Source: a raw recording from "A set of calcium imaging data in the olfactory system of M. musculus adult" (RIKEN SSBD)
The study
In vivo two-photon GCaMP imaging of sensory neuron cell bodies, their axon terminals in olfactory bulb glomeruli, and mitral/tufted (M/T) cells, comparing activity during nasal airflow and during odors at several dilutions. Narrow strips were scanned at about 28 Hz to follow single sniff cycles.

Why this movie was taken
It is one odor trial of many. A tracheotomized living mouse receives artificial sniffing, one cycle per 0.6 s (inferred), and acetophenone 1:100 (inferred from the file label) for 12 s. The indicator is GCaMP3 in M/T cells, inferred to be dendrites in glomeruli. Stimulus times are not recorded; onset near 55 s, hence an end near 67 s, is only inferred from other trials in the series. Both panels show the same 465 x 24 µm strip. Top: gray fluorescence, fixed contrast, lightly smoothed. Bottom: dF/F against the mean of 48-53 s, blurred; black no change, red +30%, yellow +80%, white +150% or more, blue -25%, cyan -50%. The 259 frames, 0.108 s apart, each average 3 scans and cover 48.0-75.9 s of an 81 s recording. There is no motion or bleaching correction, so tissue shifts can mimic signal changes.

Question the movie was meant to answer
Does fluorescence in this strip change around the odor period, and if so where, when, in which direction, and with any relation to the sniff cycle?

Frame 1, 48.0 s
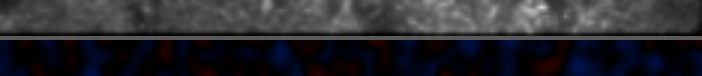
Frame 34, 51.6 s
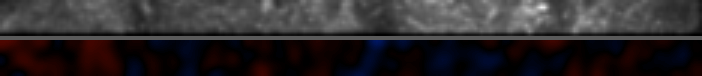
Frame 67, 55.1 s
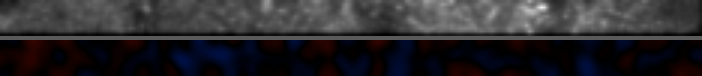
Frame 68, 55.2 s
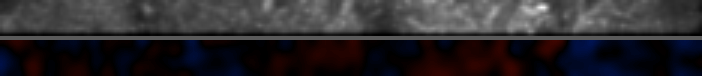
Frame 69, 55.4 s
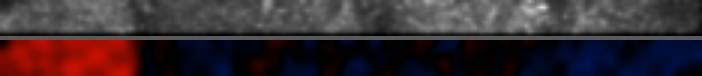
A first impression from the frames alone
The phase lag between glomeruli seems to exist before odor and to survive it. Before odor the leftmost tufts ripple nearly opposite to the tufts beyond the central gap (for example up at 51.6 s while the others are down, and down at 48.8 and 54.3 s). Stepping the airflow peaks noted at 53.5 s forward by about 0.6 s per cycle lands near 55.9 s, where those tufts peak in the first odor sniff. Stepping the leftmost high near 49.7 s forward lands near 55.7 s, its first odor peak. After odor, the returning pulses near 75.1 s also fall close to the old beat. The 0.25 s odor lag may therefore be partly a fixed property of each glomerulus, such as epithelial position, inhalation versus exhalation preference or circuit delay, rather than only a result of odor sensitivity. This weakens the receptor-affinity reading in the notes.

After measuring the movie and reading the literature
Two glomeruli keep their lag through odor
In four repeats of one odor trial in a mouse given artificial sniffs, two clusters of olfactory bulb dendrites flickered almost oppositely within each sniff before the odor, and kept about the same 0.23-second offset during it, although the odor strongly excited one and mostly suppressed the other.

Three tests this claim needs could not be run: clean air without odor in the line, a dilution series, and comparison with a recorded sniff. One test came out partly against it: after odor the leftmost compartment (A) is almost flat, and the lag that can be fitted, -0.291 s, differs from the odor value. So 'before and during odor' is what was seen; 'after' and the cause are not settled.

What was seen concerns one pair of compartments in 4 of 4 trials. Before odor the tufts beyond the central gap (C) ripple by about 5% at the sniff rate and A by 2-3%, more intermittently. A leads C by 0.227, 0.240, 0.214 and 0.256 s of a 0.60 s cycle. During odor A brightens more than threefold at first, while C, after a brief burst, falls below baseline. The lag is then 0.234, 0.233, 0.227 and 0.225 s. The paired difference is -0.006 +/- 0.033 s. Absolute timing does change: both peak about 0.07-0.12 s earlier, and a simulation shows the fit does not create this.

Averaging of scans, gamma, choice of columns and detrending do not produce the lag. Tissue motion and dark gaps carry no sniff rhythm, mismatched trials destroy the lag, and phase breaks at compartment borders.

The lag is not rigid. It is 0.27-0.28 s in the first odor cycles, and the first rise of A precedes that of C by only 0.13-0.16 s. The middle and right compartments have no measurable phase before odor. The right one rises late, yet peaks near A within each cycle. A fixed property of each glomerulus is therefore supported for this pair's steady lag, not as a rule, and receptor sensitivity may still shape onset.

The strongest rival is leaked odor driving A before the stimulus. A's early ripple is 6-8% of its odor ripple, the right compartment's weak ripple is about the size a leak predicts, and A's ripple falls with time before odor in 3 of 4 trials. Against a leak, A is weakest just when residue should be greatest, and C's large ripple is left unexplained. Inhibition of C by A is unlikely, since C ripples fully when A is quiet. The shared advance could be mechanical.

The nearest paper I opened, PMC7378796, reports sniff-locking without odor and a roughly 60 ms mitral-cell advance with odor. The probable source, Iwata et al. 2017, was not readable; from memory it already describes glomerulus-specific airflow phases and odor phase shifts. What may remain new is the conserved lag in one excited and one suppressed compartment: a new case of a known kind.

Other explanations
1. Trace odor leak drives A before odor (about 30%).
For: A is the strongest odor responder. Its pre-odor ripple is 6-8% of its odor ripple, and the same fraction of D's odor ripple predicts 0.011-0.016 against 0.007-0.016 observed in D. A's pre-odor ripple falls with time in 3 of 4 trials, and its small post-odor ripple also decays in 4 of 4, as clearing odor might.
Against: A's ripple is lowest after odor (0.004-0.013), when residue should be greatest, though adaptation could hide it. D's pre-odor fits are not significant and their lags (-0.01 to -0.16 s) do not match its odor lag (-0.19 s). A leak in A does not by itself explain C's large steady ripple or its matching advance.

2. C's rhythm is inhibition driven by A (about 10%). Against: C ripples fully after odor with A nearly flat, and its trough comes slightly before A's peak.

3. Motion, crosstalk or rendering (under 3%). Against: checks.

4. Receptor affinity alone for the steady A-C lag (about 10% as the full account, apart from the leak case). Against: the lag exists before odor. It may still shape first-rise lags and D.

5. The shared advance is mechanical: the odor valve changes the flow cycle. Untested, and compatible with the best reading. A near-equal shift in an excited and a suppressed compartment suggests a shared cause.

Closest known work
Nearest opened: PMC7378796 (keyword passages). Same: sniff-locked OSN glomeruli and M/T cells without odor; putative mitral cells fire earlier with odor (206.7 versus 268.6 ms), close to our shared advance. It cites Iwata 2017 for sniff-locking in calcium population averages. Left as possibly new: one excited and one suppressed compartment keeping their lag before and during odor; the passages read do not compare such pairs.

PMC6597857 (passages): artificial inhalation with two-photon imaging; diverse M/T latencies; clean-air responses in 9.5% of superficial tufted cells and 0 of 89 mitral cells; one suppressed cell responding alike to clean air and odor. Single 0.25 Hz inhalations; no lag comparison seen.

PMC6397951 (passages): glomerulus-specific odor onset latencies in juxtaglomerular cells, not M/T tufts.

PMC8059884 (passages): diverse inhalation-linked glutamate input; cites OSN latency as glomerulus- and odorant-specific.

PMC13116878 (passages): stable glomerulus-specific basal activity partly driven by airflow; no phase analysis seen.

Iwata et al. 2017: probable source, not opened; could remove any novelty.

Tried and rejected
- Motion, crosstalk and global artefact: rejected.
- Chance lag: rejected by mismatched trials and bootstrap.
- Processing: the source file averages 3 scans per 0.108 s frame, the same for all columns, which cannot create a lag between compartments at 5.6 frames per cycle. The dF/F projection was not used for the lags; column averages of the gray panel were. Gamma on or off, full or interior columns, detrending degree 3-8 and one or two harmonics leave pre at -0.22 to -0.26 s and odor at -0.22 to -0.24 s. Less than 1% of A pixels saturate during odor; 1-3% of C pixels do at onset. The excerpt (48-75.9 s) hides earlier airflow and any earlier leak.
- Fit bias as the cause of the advance: rejected by simulation (0.00, SD 0.013 s). Clock choice: 0.057-0.134 s across 1.664-1.668 Hz.
- Leak: tested by ripple scaling; not rejected.
- A fixed lag for every glomerulus: not supported.
- Preservation after odor: not established.
- Not runnable: no-odor control, dilution series, sniff trace, 28 Hz scans.

